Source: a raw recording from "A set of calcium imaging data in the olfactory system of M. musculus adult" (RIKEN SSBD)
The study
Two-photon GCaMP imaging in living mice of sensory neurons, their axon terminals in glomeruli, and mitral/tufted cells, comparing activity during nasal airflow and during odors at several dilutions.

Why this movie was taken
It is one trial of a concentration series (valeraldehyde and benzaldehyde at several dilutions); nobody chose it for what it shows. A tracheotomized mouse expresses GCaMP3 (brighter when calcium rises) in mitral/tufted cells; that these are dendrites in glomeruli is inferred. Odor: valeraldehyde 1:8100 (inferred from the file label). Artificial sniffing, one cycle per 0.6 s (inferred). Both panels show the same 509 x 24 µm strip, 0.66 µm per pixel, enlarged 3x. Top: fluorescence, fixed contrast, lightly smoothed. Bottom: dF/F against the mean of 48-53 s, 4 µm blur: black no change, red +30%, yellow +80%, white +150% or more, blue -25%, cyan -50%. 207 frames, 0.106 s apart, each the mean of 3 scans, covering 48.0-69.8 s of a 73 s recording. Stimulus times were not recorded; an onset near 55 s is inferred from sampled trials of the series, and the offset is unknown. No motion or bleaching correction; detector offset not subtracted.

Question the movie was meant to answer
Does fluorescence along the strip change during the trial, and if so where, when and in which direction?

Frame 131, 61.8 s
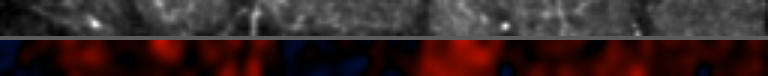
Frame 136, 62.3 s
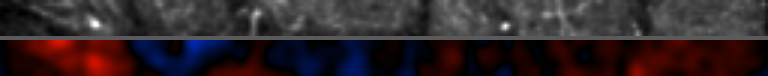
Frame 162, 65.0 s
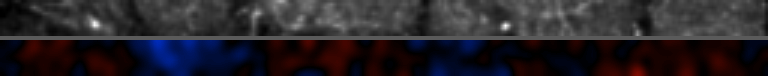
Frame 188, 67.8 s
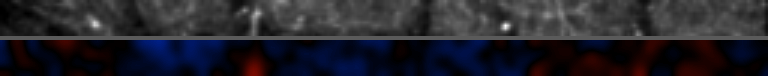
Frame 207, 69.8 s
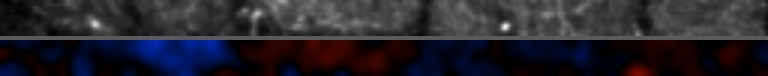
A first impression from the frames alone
Calcium stays below rest for about 8 s after the odor response, in one glomerulus only. Seen: after its drive ends, the rounded glomerulus settles about 8% below the 48-53 s mean and is still 7-11% low at the end, with no recovery. The loss largely fills its borders, and its weak 0.6 s resting rhythm shrinks to less than half. The glomerulus past the midpoint gap reached a similar peak (about 104%) but ends only about 2% low. Established: calcium can fall below rest only if there was resting entry or standing indicator signal to lose. Inference: sensory axons may have adapted and lost their airflow-driven input, or inhibition may persist; losing the mean and the rhythm together suits a lost airflow input. My summary notes that a stronger response of this glomerulus to benzaldehyde 1:8100 left almost no early dip, so response size alone does not predict it. The 48-53 s baseline includes the 49.8 s burst, which slightly exaggerates the dip, and focal drift is not excluded.

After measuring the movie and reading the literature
Glomerulus dims and loses sniff rhythm after odor
In one recording, a cluster of nerve-cell dendrites in a mouse's smell centre stayed about 10% dimmer than before the odor until the movie ended and nearly lost its small pulse at the sniffing rhythm; the pulse also vanished for a time in all five recordings opened, but a dip this deep appeared in only one.

What could not be tested comes first: there is no odor-free trial, no image of sensory axons, no trial with airflow stopped after odor and no structural marker. The cause is therefore inferred.

What is seen is firm for this one movie. After its response to dilute valeraldehyde ends near 62 s, the rounded glomerulus settles about 9% below rest and is near 11% below at the end. Post-odor blocks (-8.2 to -11.7%) do not overlap pre-odor ones (-4.7 to +4.0%), and the early burst matters by only about a point. The loss stops at the glomerulus's borders and follows its odor-response pattern. Its 0.6 s rhythm drops from 2.1-3.0% to between 0.3 and 0.9%, while the same measurement finds the rhythm preserved in neighbours.

The series narrows the claim. This glomerulus loses its rhythm for a time in 5 of 5 movies, but it returns in two. A dip this deep occurs in 1 of 5, and a smaller one (-3.8%) in one other. Across all regions, 5 of 35 region-trials dip by 3.5% or more; all five responded strongly and all five have weakened rhythm, and none of 13 weak responders dips. 'One glomerulus only' holds here, but in benzaldehyde 1:8100 three regions dip.

Several measurements speak against a simple rule. Sixteen of 21 strong responses leave no dip. A neighbouring glomerulus responds strongly at high valeraldehyde dose and its rhythm grows. Another loses its rhythm while 29% above rest. In benzaldehyde 1:100 this glomerulus loses rhythm with almost no change in level. Slow changes of several percent also occur in regions with little response.

I lean towards adaptation of the glomerulus's own sensory input, including its airflow-driven part (about 40%). The best support is that at high dose it falls silent early and revives in sniff-locked pulses, sooner at 1:300 than at 1:100. Inhibition inside the bulb (about 35%) is nearly as likely, since only output dendrites were imaged.

The nearest paper opened, PMC8474650, already reports single mitral/tufted glomeruli falling below rest. PMC13116878 reports that resting glomerular calcium depends partly on airflow. What remains new is a dip of at least 7 s after one response, joined to a weakened sniff rhythm. The probable source paper could not be read and may plot these traces. The deciding experiment is to image sensory axons and dendrites together beside a red marker, stopping airflow after odor.

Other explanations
1. Persistent inhibition within the bulb (about 35%). For: suppressed mitral/tufted glomeruli are known and the switching types were not seen in input glomeruli (PMC8474650); G4 in Bz 1:8100 can lose rhythm without a strong response. Against: confined to the strongest responder in this movie, neighbours unchanged or raised. Inhibition within one glomerulus cannot be told from input adaptation here.
2. Cell-intrinsic after-effect, such as calcium pumping or potassium-driven hyperpolarisation (about 10%). For: the dip follows the response pattern (r=-0.81). Against: a stronger response of the same glomerulus left less dip (Bz 1:8100, mean response 113 against 60).
3. Elevated baseline or spontaneous slow fluctuation (about 10% as main cause; may contribute). For: L and G5 drift by several percent, baseline only 7 s. Against: no pre-odor block below -4.7%.
4. Axial drift, motion or bleaching (about 5% as the whole cause). For: spot dimming, no red marker. Against: small lateral shift, sharp confinement, neighbours preserved, rhythm phases differ between regions (G1 -111, G2 +100, G4 -49 degrees).

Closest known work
Nearest: PMC8474650 (passages opened). Two-photon mitral/tufted glomeruli, mouse: most return to baseline after odor, 9/500 suppressed by odor, 18/500 switch to suppression on repeated odor, 2/500 off-activity then suppression. Same: single glomeruli below rest beside normal responders. Differs, and what is left as new: a dip lasting at least 7 s after one response, with weakening of the sniff rhythm in the same glomerulus.
PMC13116878 (passages opened): resting glomerular calcium is glomerulus-specific and falls when the nostril is plugged; much slower, no brief-odor dip.
PMC4585128 (passages opened): 30 s odor reduces later mitral/tufted responses to about 70%, recovering by 6 min, attributed to sensory adaptation; resting level not reported in the passages read.
PMC8578712 (passages opened): suppression in mitral/tufted tufts survives GABA-B block, so is largely not presynaptic; measured only to 0.5 s after odor. This favours rival 1.
PMC4672005 (passages opened): adaptation acts like a 3-10-fold lower concentration; spikes during odor.
PMC3578271 (passages opened): odor-inhibited and offset-responding juxtaglomerular cells.
PMC8369031 (passages opened): adaptation review, nothing matching. PMC5960692 (passages opened): post-odor calcium in flies. PMC6666444 (recalled lead): not available.

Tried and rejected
Could processing have made it? Averaging three scans leaves 9.4 frames per second, enough for a 1.67 Hz rhythm, and is the same before and after, so it cannot create a selective loss. The 4 um blur cannot spread a dip over an 85-pixel (56 um) glomerulus from outside. The excerpt stops at 69.8 of 73 s and so hides any recovery. The narrow 24 um strip samples part of the glomerulus, and single-plane imaging leaves axial drift open. Baseline choice adds about one point; the unsubtracted offset alters depth, not sign.
Rejected as full causes: 49.8 s burst, lateral motion, duplicates and saturation, bleaching, common mechanical rhythm.
Rejected rules: response size sets the dip (16 of 21 strong responses have none); a strong response always removes rhythm (G2 rises); rhythm loss sets the dip (Bz 1:100 G1).
A zero-sum calibration of the blue scale implied twice the depth; ratios to gray were inconsistent at low amplitude, so the gray panel was rescaled by its positive-side gain. One script failed and was rerun. The last search was refused.

